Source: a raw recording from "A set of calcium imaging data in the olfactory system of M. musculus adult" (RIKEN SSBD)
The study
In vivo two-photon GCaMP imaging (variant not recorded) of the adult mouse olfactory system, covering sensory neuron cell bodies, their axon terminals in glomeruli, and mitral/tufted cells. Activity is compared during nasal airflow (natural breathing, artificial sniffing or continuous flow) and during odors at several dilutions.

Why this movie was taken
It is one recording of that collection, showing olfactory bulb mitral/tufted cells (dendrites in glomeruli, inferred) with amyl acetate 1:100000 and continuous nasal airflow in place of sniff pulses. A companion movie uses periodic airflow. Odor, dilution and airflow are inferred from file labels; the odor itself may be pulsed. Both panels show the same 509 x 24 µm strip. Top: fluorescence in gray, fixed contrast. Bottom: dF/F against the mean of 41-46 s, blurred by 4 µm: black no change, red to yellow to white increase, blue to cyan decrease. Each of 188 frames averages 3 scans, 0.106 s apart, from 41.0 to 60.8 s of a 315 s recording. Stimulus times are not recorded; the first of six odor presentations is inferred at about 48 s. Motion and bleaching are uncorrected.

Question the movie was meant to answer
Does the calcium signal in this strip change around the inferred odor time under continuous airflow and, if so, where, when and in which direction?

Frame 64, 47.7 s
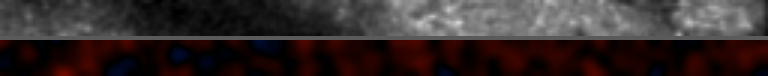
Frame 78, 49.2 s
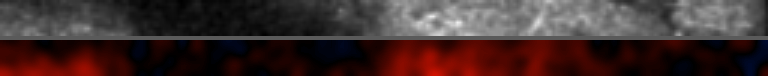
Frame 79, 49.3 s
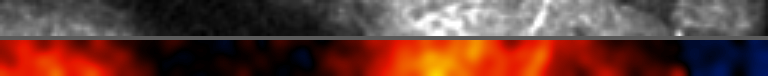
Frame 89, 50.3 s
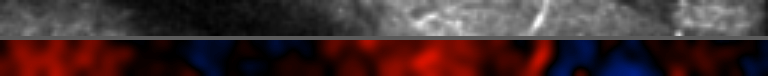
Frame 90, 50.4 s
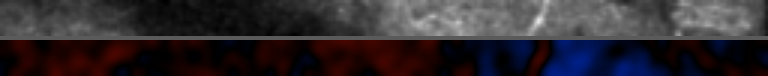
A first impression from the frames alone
Candidate odor response comes as two waves about half a second apart, although the airflow is continuous. Seen: the centre and distant neuropil switch on at 49.2 s, peak near 60% at 49.5 s, sag at 49.8 s, rise again at 50.0 s and are back near their means by 50.5 s. No pre-odor event in these regions is comparable. Known: sniffing normally imposes a rhythm on sensory input, and continuous flow should remove it. Inferred: the rhythm could come from the bulb circuit (recurrent tufted excitation checked by periglomerular or granule inhibition), from residual breathing, or from pulsed odor delivery. The notes report a similar spacing (0.6 s) in the companion periodic-flow recording. If the spacing is the same in both modes, it points to a source that does not depend on airflow. Dendritic detail stays sharp during the rise, so focus loss does not explain it.

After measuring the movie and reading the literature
Smell response comes twice despite steady airflow
In one event in one mouse recording, two separate patches of the brain's first smell centre brightened together twice, about 0.6 seconds apart, although the nasal airflow was labelled as steady; whether the odor supply or the brain circuit made the rhythm is untested.

The tests that would decide the cause could not be run: no odor-concentration, flow or breathing trace, no sensory axon imaging and no second continuous-flow presentation are available. What follows rests on one event.

Mitral and tufted cells usually receive odor in packets set by each sniff. Under airflow labelled continuous, a single sustained response would be the simple expectation. Instead the central patch rose to 91%, sagged to 43% at 49.79 s, recovered to 87% and was near baseline by 50.43 s; the left patch went 137%, 34%, 71%. Intervals are 0.60 and 0.61 s. A single plateau with the movie's own noise never produced sags this deep in these two regions (0 of 116 overlapping windows each). Support is moderate at the entry and dendrite (4 and 3 of 116) and absent right of centre (80 of 116). Twenty-four of 35 responding tiles show two peaks. The strip barely moved, the unlabelled gap stayed flat, and both waves lit the same structures. Three-scan averaging would blunt the sag rather than create it. The observation is confirmed for two regions in one event.

The companion periodic movie also shows two waves, but they match its 0.599 s artificial sniff. It is therefore no evidence for a rhythm free of airflow. It is a positive control: tests that find the sniff rhythm there find none in the continuous-flow baseline.

The cause is inferred. The patches, about 130 µm apart, move together with a lag of 0.04 s, below one frame, and the response lasts about one second in both modes. A shared fluctuating drive during odor delivery is the leading explanation. Against it, no such fluctuation is visible before odor, and the second wave is half the first on the left but nearly equal in the centre, which needs different adaptation.

A circuit rhythm remains possible: similar bursts occur spontaneously in a neighbouring patch, but singly and irregularly, and left and centre are nearly uncorrelated at baseline (r 0.07). Rat work found no slow rhythm under continuous deodorized airflow (PMC3027679), and absence of slow patterning in continuous odor is cited in PMC3432043. An onset-offset pair is a third option; known OFF neurons are distinct cells (PMC3578271), unlike the same pixels here.

The source paper could not be read, and the file name suggests the trace may be in its figures. No matching report was found. What may be new is one double odor response under flow labelled continuous; its modest interest depends on the five unseen presentations and an odor trace.

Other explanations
Circuit rhythm triggered by odor (about 28%). FOR: no baseline sign of cycling airflow; single bursts of similar width (0.26-0.35 s) occur spontaneously in the rightmost patch. AGAINST: those bursts are single and irregular; the near-zero lag needs coupling between patches, yet left and centre are almost uncorrelated at baseline (r 0.07); rat reports find no slow rhythm under continuous deodorized flow (PMC3027679) and cite its absence in continuous odor (PMC3432043).
Onset plus offset, or adaptation and rebound (about 17%). FOR: OFF responses exist in juxtaglomerular neurons (PMC3578271). AGAINST: both waves activate the same pixels, whereas those OFF neurons are distinct cells. Pulse timing is unknown.
Residual breathing (about 8%). AGAINST: no significant rhythm in baseline; breathing that acts only when odor is present is not excluded.
Motion, focus, common-mode light or chance (about 2% for left and centre). AGAINST: shift at most 0.2 px, gap unaffected, 0 of 116 plateau simulations reach the sag. For the right-of-centre region alone chance is adequate (80 of 116).

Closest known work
Nearest: PMC3027679 (opened by passages): anesthetized rat with nasal flow uncoupled from breathing; continuous deodorized airflow never induced a slow LFP rhythm. Same: our odor-free baseline lacks one. Left as new: a double response to odor under flow labelled continuous, in mouse mitral/tufted calcium signals (1 event).
PMC3432043 (opened by passages): cites earlier work that slow patterning was not seen during continuous odor stimulation; intracellular rat recordings; opposite to a circuit-rhythm reading.
PMC13330860 (opened by passages): human bulb theta (2-8 Hz) during long sniffs; inhalation present and a different species and signal.
PMC8059884 (opened by passages): diverse, including biphasic, glutamate input to mitral/tufted cells; inhalation-linked.
PMC6597857 (opened by passages): artificial inhalation with calcium imaging; no continuous-flow match in passages read.
PMC3578271 (opened by passages): OFF responses in juxtaglomerular cells; different cells.

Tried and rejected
Hidden 0.6 s rhythm in the continuous-flow baseline: not found, while the same tests found it strongly in the periodic movie. Motion or focus: no. Different structures in each wave: no, though the left patch is weaker in the second. Single noisy plateau: rejected for left and centre, not for right of centre; entry and dendrite moderate. Two waves in all tiles: not so, 24 of 35. Source paper and earlier reports of double responses under continuous flow: not found.

